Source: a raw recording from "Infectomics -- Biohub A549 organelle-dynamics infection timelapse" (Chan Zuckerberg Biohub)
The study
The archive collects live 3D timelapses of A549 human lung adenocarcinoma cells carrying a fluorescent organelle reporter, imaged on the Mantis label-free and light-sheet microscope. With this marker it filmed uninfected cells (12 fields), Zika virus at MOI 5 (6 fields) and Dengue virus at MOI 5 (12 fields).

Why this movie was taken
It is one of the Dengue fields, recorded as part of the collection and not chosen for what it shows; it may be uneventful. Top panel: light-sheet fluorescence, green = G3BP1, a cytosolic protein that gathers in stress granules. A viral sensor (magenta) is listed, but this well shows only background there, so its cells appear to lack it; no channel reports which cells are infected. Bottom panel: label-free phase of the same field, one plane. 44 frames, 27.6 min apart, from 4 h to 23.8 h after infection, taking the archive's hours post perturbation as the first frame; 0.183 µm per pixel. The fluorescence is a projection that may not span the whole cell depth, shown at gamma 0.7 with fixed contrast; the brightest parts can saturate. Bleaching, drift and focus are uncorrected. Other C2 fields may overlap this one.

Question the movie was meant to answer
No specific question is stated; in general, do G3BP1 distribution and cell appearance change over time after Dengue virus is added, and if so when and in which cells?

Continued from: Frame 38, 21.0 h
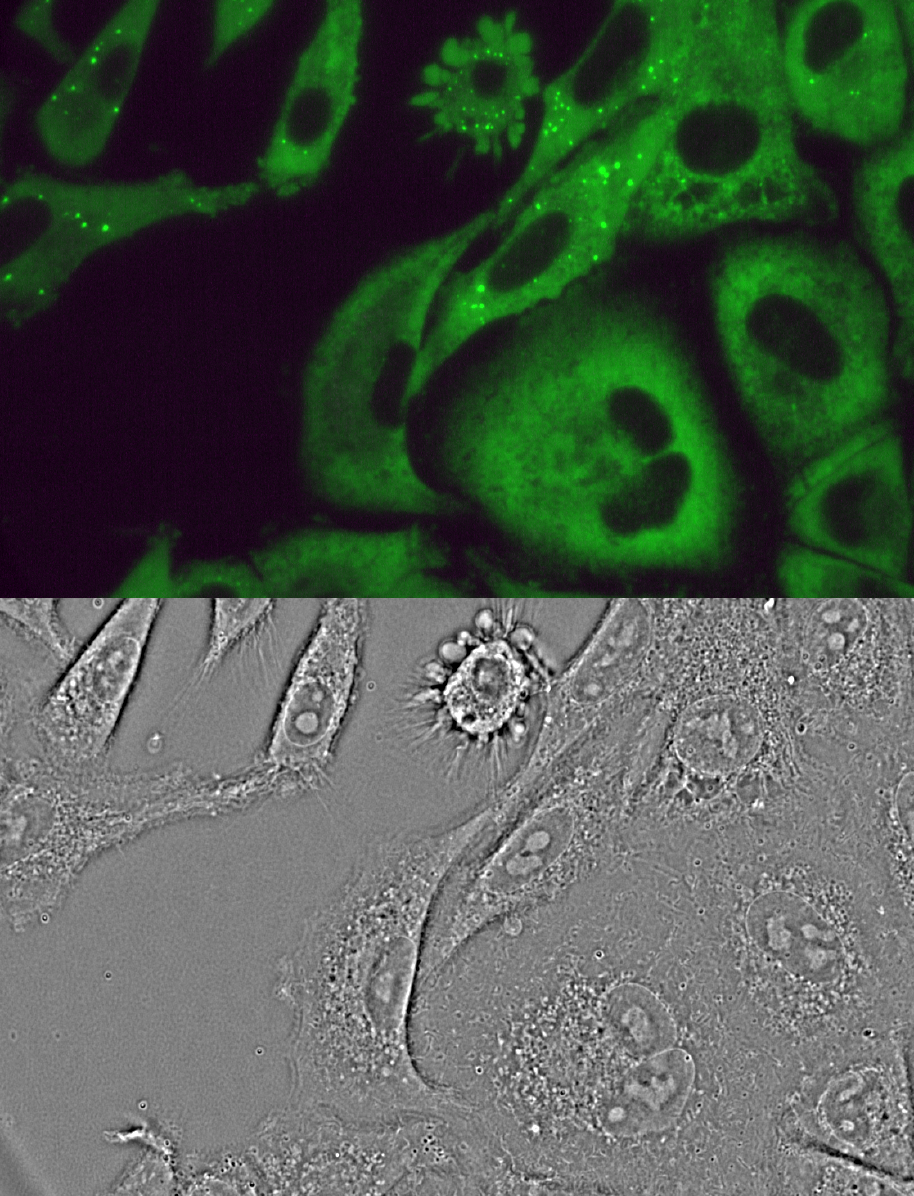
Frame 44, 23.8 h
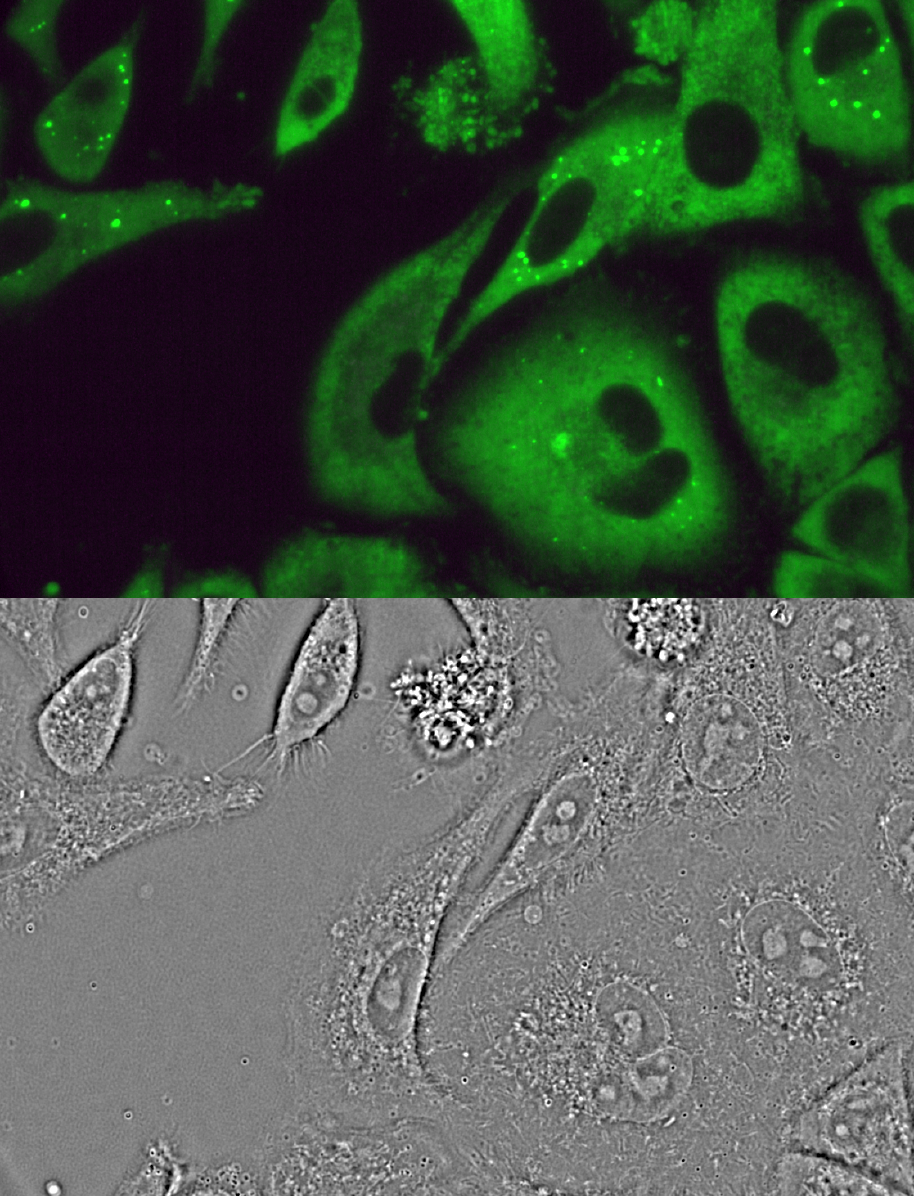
The stress response now reaches the binucleate cell. Its cytosol fills with many fine G3BP1 puncta by 22.4 h; these brighten by 22.9 h, then become sparse by 23.8 h, with a larger patch in the organelle zone. Its long smoothness was therefore at least partly delay. Fusion and partial disassembly would fit the change, though focus may hide fine granules. The lower elongated cell's granules become fewer and larger, and the cell beyond the triangular one also keeps a few large, bright ones, while the flat edge cell stays smooth.

The vacuolated cell fragments into blebs by 21.5 h and stays that way, supporting apoptosis. A second blebbing body appears by 22.9 h as the granule-bearing upper elongated cell vanishes, so that cell probably died too. Prolonged or repeated translational arrest or dengue damage could contribute, but granules alone do not predict death: the binucleate and lower elongated cells remain spread.

The triangular cell clears most of its vacuoles by 23.8 h and its fine puncta are no longer clear, suggesting that both the swelling and its second granule response are reversible.

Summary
G3BP1 is dispersed in unstressed cytosol and condenses with untranslated mRNA when initiation stalls. At 4.0 h these A549 cells showed no clear granules. They kept migrating and dividing, with divisions completed by 4.5, 6.8, 16.4 and 18.7 h. Two neighbours became one binucleate cell by 6.3 h.

One cell assembled granules at 8.6 h and had cleared them by 10.4 h. The vacuolated cell followed at 14.1 h and the triangular cell at 15.1 h; the latter was smooth again by 17.4 h. Granules appeared in cells across the open space (17.8-18.3 h), then almost together in the two elongated cells and again in the triangular cell (20.1 h), and in the binucleate cell (22.4 h). The vacuolated cell thinned to a few puncta by 18.7 h and refilled by 20.6 h. Fine puncta often gave way to fewer, larger bodies, as expected of fusing condensates, although focus limits what is seen. The vacuolated cell blebbed at 21.0 h and then fragmented, probably by apoptosis; the upper elongated cell probably died by 22.9 h. The flat edge cell stayed smooth throughout.

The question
The movie answers this partly. G3BP1 distribution does change: dispersed at first, granular in one cell from 8.6 to 10.0 h, in the vacuolated and triangular cells by 15.5 h, and in several more from about 18 h to 23.8 h. Onset is staggered and responses can reverse and recur. Cell appearance also changes late, with blebbing and fragmentation from 21.0 h.

Other fields support a link to infection. Clear puncta here rise from about 0.7 per 1000 µm² of cell area before 13 h to 5-7 at 15.5 and 20-23 h. Another field of this well and one in a second dengue well rise similarly, from about 13-15 h. Three uninfected fields, imaged the same way, stay at or below about 1.4 throughout. Imaging alone is therefore an unlikely cause, but the controls come from one well, and no channel here reports infection. Accumulating dengue RNA activating PKR could explain the timing. Smooth cells may be uninfected, or infected with granules suppressed: in other work, dengue represses host translation without granules, so dispersed G3BP1 does not prove normal translation (PMC5225315).

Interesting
1. Two adjacent cells merged between 5.8 and 6.3 h, and their G3BP1 evened out. I am confident of the merger but not its cause. Failed separation of sisters seems likelier than viral fusion: in an uninfected field, three packed cells appear where a binucleate cell had been, and one multinucleate cell appears to re-form from them. Earlier imaging with membrane and midbody markers, plus merger rates in uninfected wells, would test this.

2. Granules cycled within living cells: the triangular cell cleared and formed them again, and the vacuolated cell nearly cleared and refilled, suggesting reversible, repeated translational arrest. Confidence is moderate, because focus can hide fine puncta. In other work, hepatitis C virus drives oscillating granules in interferon-treated liver cells (PMC4996823), and dengue gave only a few sporadically oscillating ones in Huh7 cells (PMC5225315). Full-depth imaging with a translation reporter, a dengue reporter and PKR knockout would test whether dengue drives this cycling.

3. Two granule-bearing cells probably died while others stayed spread, so granules alone did not set fate. The deaths are fairly secure, especially the vacuolated cell's, which came within half an hour of its granules refilling, but a causal link to granules is weak. Tracking many cells with a caspase reporter and viral RNA staining could separate viral load from granule duration.

